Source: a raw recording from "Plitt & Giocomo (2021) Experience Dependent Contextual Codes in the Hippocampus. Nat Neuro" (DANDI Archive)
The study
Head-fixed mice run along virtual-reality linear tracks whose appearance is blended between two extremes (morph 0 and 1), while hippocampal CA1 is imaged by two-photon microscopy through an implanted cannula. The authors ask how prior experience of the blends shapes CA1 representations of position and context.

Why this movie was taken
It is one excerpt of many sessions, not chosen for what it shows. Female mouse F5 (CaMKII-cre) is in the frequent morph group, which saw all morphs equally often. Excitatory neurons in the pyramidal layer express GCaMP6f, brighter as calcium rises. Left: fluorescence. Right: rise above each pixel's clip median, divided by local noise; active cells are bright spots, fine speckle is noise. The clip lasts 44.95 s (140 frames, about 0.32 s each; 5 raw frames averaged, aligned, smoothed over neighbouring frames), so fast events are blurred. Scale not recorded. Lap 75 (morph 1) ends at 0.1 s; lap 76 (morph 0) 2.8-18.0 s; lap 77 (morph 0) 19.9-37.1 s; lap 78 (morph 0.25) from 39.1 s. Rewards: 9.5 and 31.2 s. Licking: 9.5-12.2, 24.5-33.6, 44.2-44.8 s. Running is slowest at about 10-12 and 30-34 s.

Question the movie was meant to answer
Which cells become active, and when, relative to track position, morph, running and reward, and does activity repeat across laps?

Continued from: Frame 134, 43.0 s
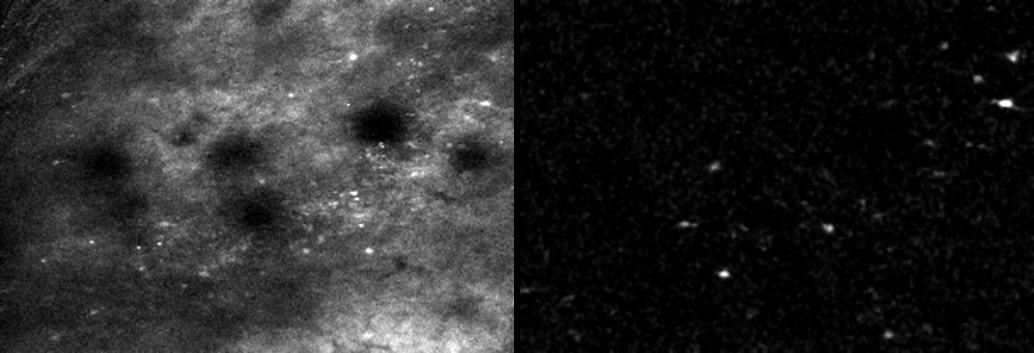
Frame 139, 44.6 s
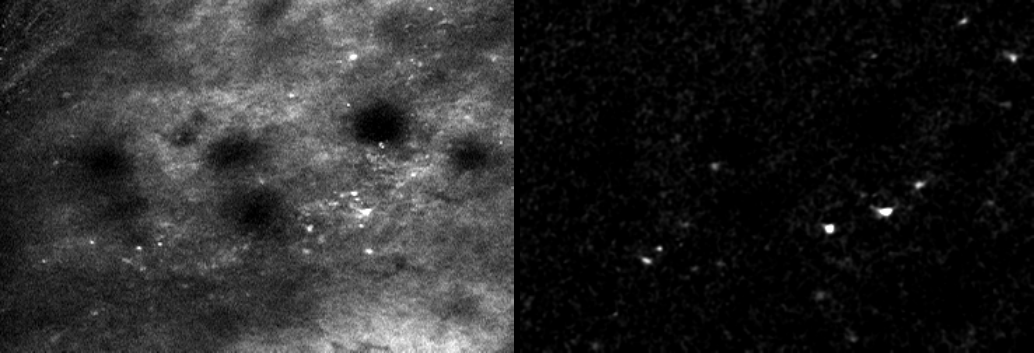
CA1 narrows its strong activity to two sustained neurons in the active band about 4-5 s into lap 78 (morph 0.25), as the mouse begins to lick. The previous set drops out in steps: a neuron lower in the tissue is faint by 43.3 s, and the strong one near the edge dims by 43.7 s, while its neighbour peaks later and is still visible at 44.6 s. Two cells on the opposite side flare at 43.3-43.7 s; one then fades and the other lingers weakly.

One band neuron, weak at 43.0 s, is bright from 43.3 s, and the second follows at 43.7 s. Both stay intense through 44.6 s, so they probably keep firing. Because both precede licking at 44.2 s, lick onset did not start them; position or reward anticipation fits better. A third band neuron and a close pair become clear only by 44.6 s, so licking could contribute there. One of that pair also fired at this part of the track on lap 76, near 235 cm, but again at that lap's end, so it is not a clean single-field place cell.

The field-wide fluorescence rises by about 1% at this lick onset, but an equal swell at 43.0 s came before any licking, so these rises do not track licking.

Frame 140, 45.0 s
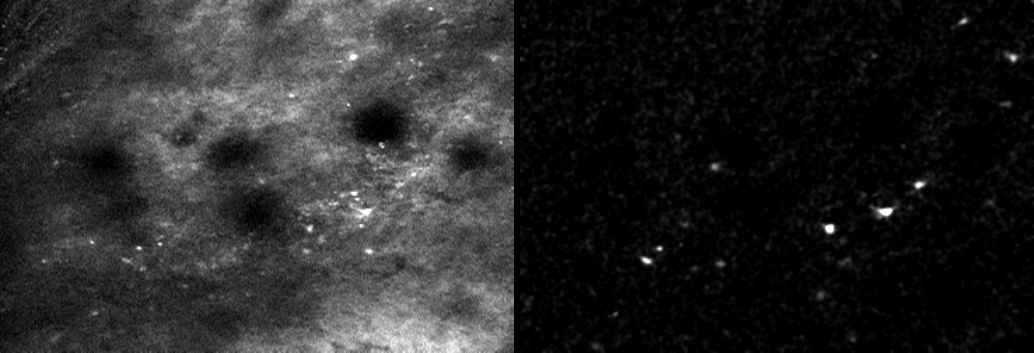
CA1 holds the same small set of neurons active as the clip ends, about 6 s into lap 78 (morph 0.25). The two sustained band neurons stay intense, now bright for well over a second, so they probably keep firing rather than only fading from an earlier burst. The third band neuron and the lower member of the close pair strengthen slightly, and a weak cell near that pair becomes a little clearer. Because neighbouring frames are smoothed together, these small gains may be one slow rise rather than new firing.

Licking has begun but no reward has arrived, so approach to an expected reward location, position or slowing could each sustain this set. The clip cuts off before any of these cells switches off, leaving their field widths unknown.

Across the movie, CA1 relays activity through sparse, overlapping sets that mostly change from lap to lap. Only a few cells return near the same place: a pair early on laps 76, 77 and 78, and an end-of-lap cell on laps 75 and 76 but not 77. Single laps in one focal plane cannot say whether the rest remapped or simply did not fire.

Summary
Dorsal CA1 represents experience with sparse sets of excitatory neurons. When a cell fires, calcium enters and GCaMP6f brightens, then fades over hundreds of milliseconds. Throughout the movie CA1 passed activity between small, overlapping sets, as successive place fields would, probably with inhibition keeping each set small.

Handovers occurred at the end of lap 75, in the gap that followed, with a brief crowd at 2.3-2.6 s, and through lap 76 (3.2-8.1 s). After the 9.5 s reward, activity narrowed to two neurons that strengthened again while the mouse stood still; turnover resumed by 12.6 s as running recovered. In lap 77 the relay continued despite licking from 24.5 s. New cells joined before reward (29.4-30.7 s), and about nine signals came on at 31.4-31.7 s, just after it. Most faded within a second, but a far neuron and a band neuron stayed active past licking and were lost by 36.2 s. In lap 78, two band neurons remained bright from about 43.5 s to the end.

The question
Partly. The movie shows when cells become active: staggered sets during running, a few sustained cells around both rewards and near-synchronous groups at 2.3, 14.9 and 31.7 s. Several sustained cells preceded reward or licking, so neither started them.

Repetition is limited. Of roughly 70 responses on lap 76 and 50 on lap 77, both morph 0, only one close pair returned at a similar position, peaking near 125-130 cm; it also fired in the gap before lap 78 and near 120 cm on that lap (morph 0.25). One end-of-lap cell fired at the ends of lap 75 (morph 1) and lap 76 but not lap 77. One cell fired near 155-180 cm on laps 76 and 78 but not 77. The cells sustained at the two rewards were different, and the rewards came at 237 and 354 cm. Lap 76's two stayed silent when the mouse passed 237 cm on lap 77, so position alone did not drive them. Low repetition could mean unreliable single-lap firing or speed and reward differences; too few laps separate these from morph effects.

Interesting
First, several neurons were recruited almost together at 31.7 s, just after lap 77's reward, then mostly fell silent. This could be a sharp-wave ripple or a reward response. I am confident of the shared onset, but not its cause: lap 76's reward had no such burst, and similar groups appeared during running. Simultaneous electrical recording, with rewards omitted on some laps, would test it.

Second, a few cells stay bright in raw fluorescence throughout without matching rises above their medians. They may overexpress GCaMP, have persistently high calcium or be unhealthy. The persistence is clear, the explanation a guess. Imaging at a calcium-insensitive excitation wavelength and checking for nuclear filling would help separate these.

Third, different neurons became active in the gaps at 1.0-2.6 and 37.2-38.2 s, with no strongly active cell shared. At least one also fired on the track, so these need not be gap-specific cells. The end-of-lap cell, by contrast, peaked within half a second after laps 75 and 76 ended, across opposite morphs. It might mark the track's end or the disappearing scene. The repeat is clear, the meaning a guess. Tracking identified cells across many gaps of varied duration would test this.

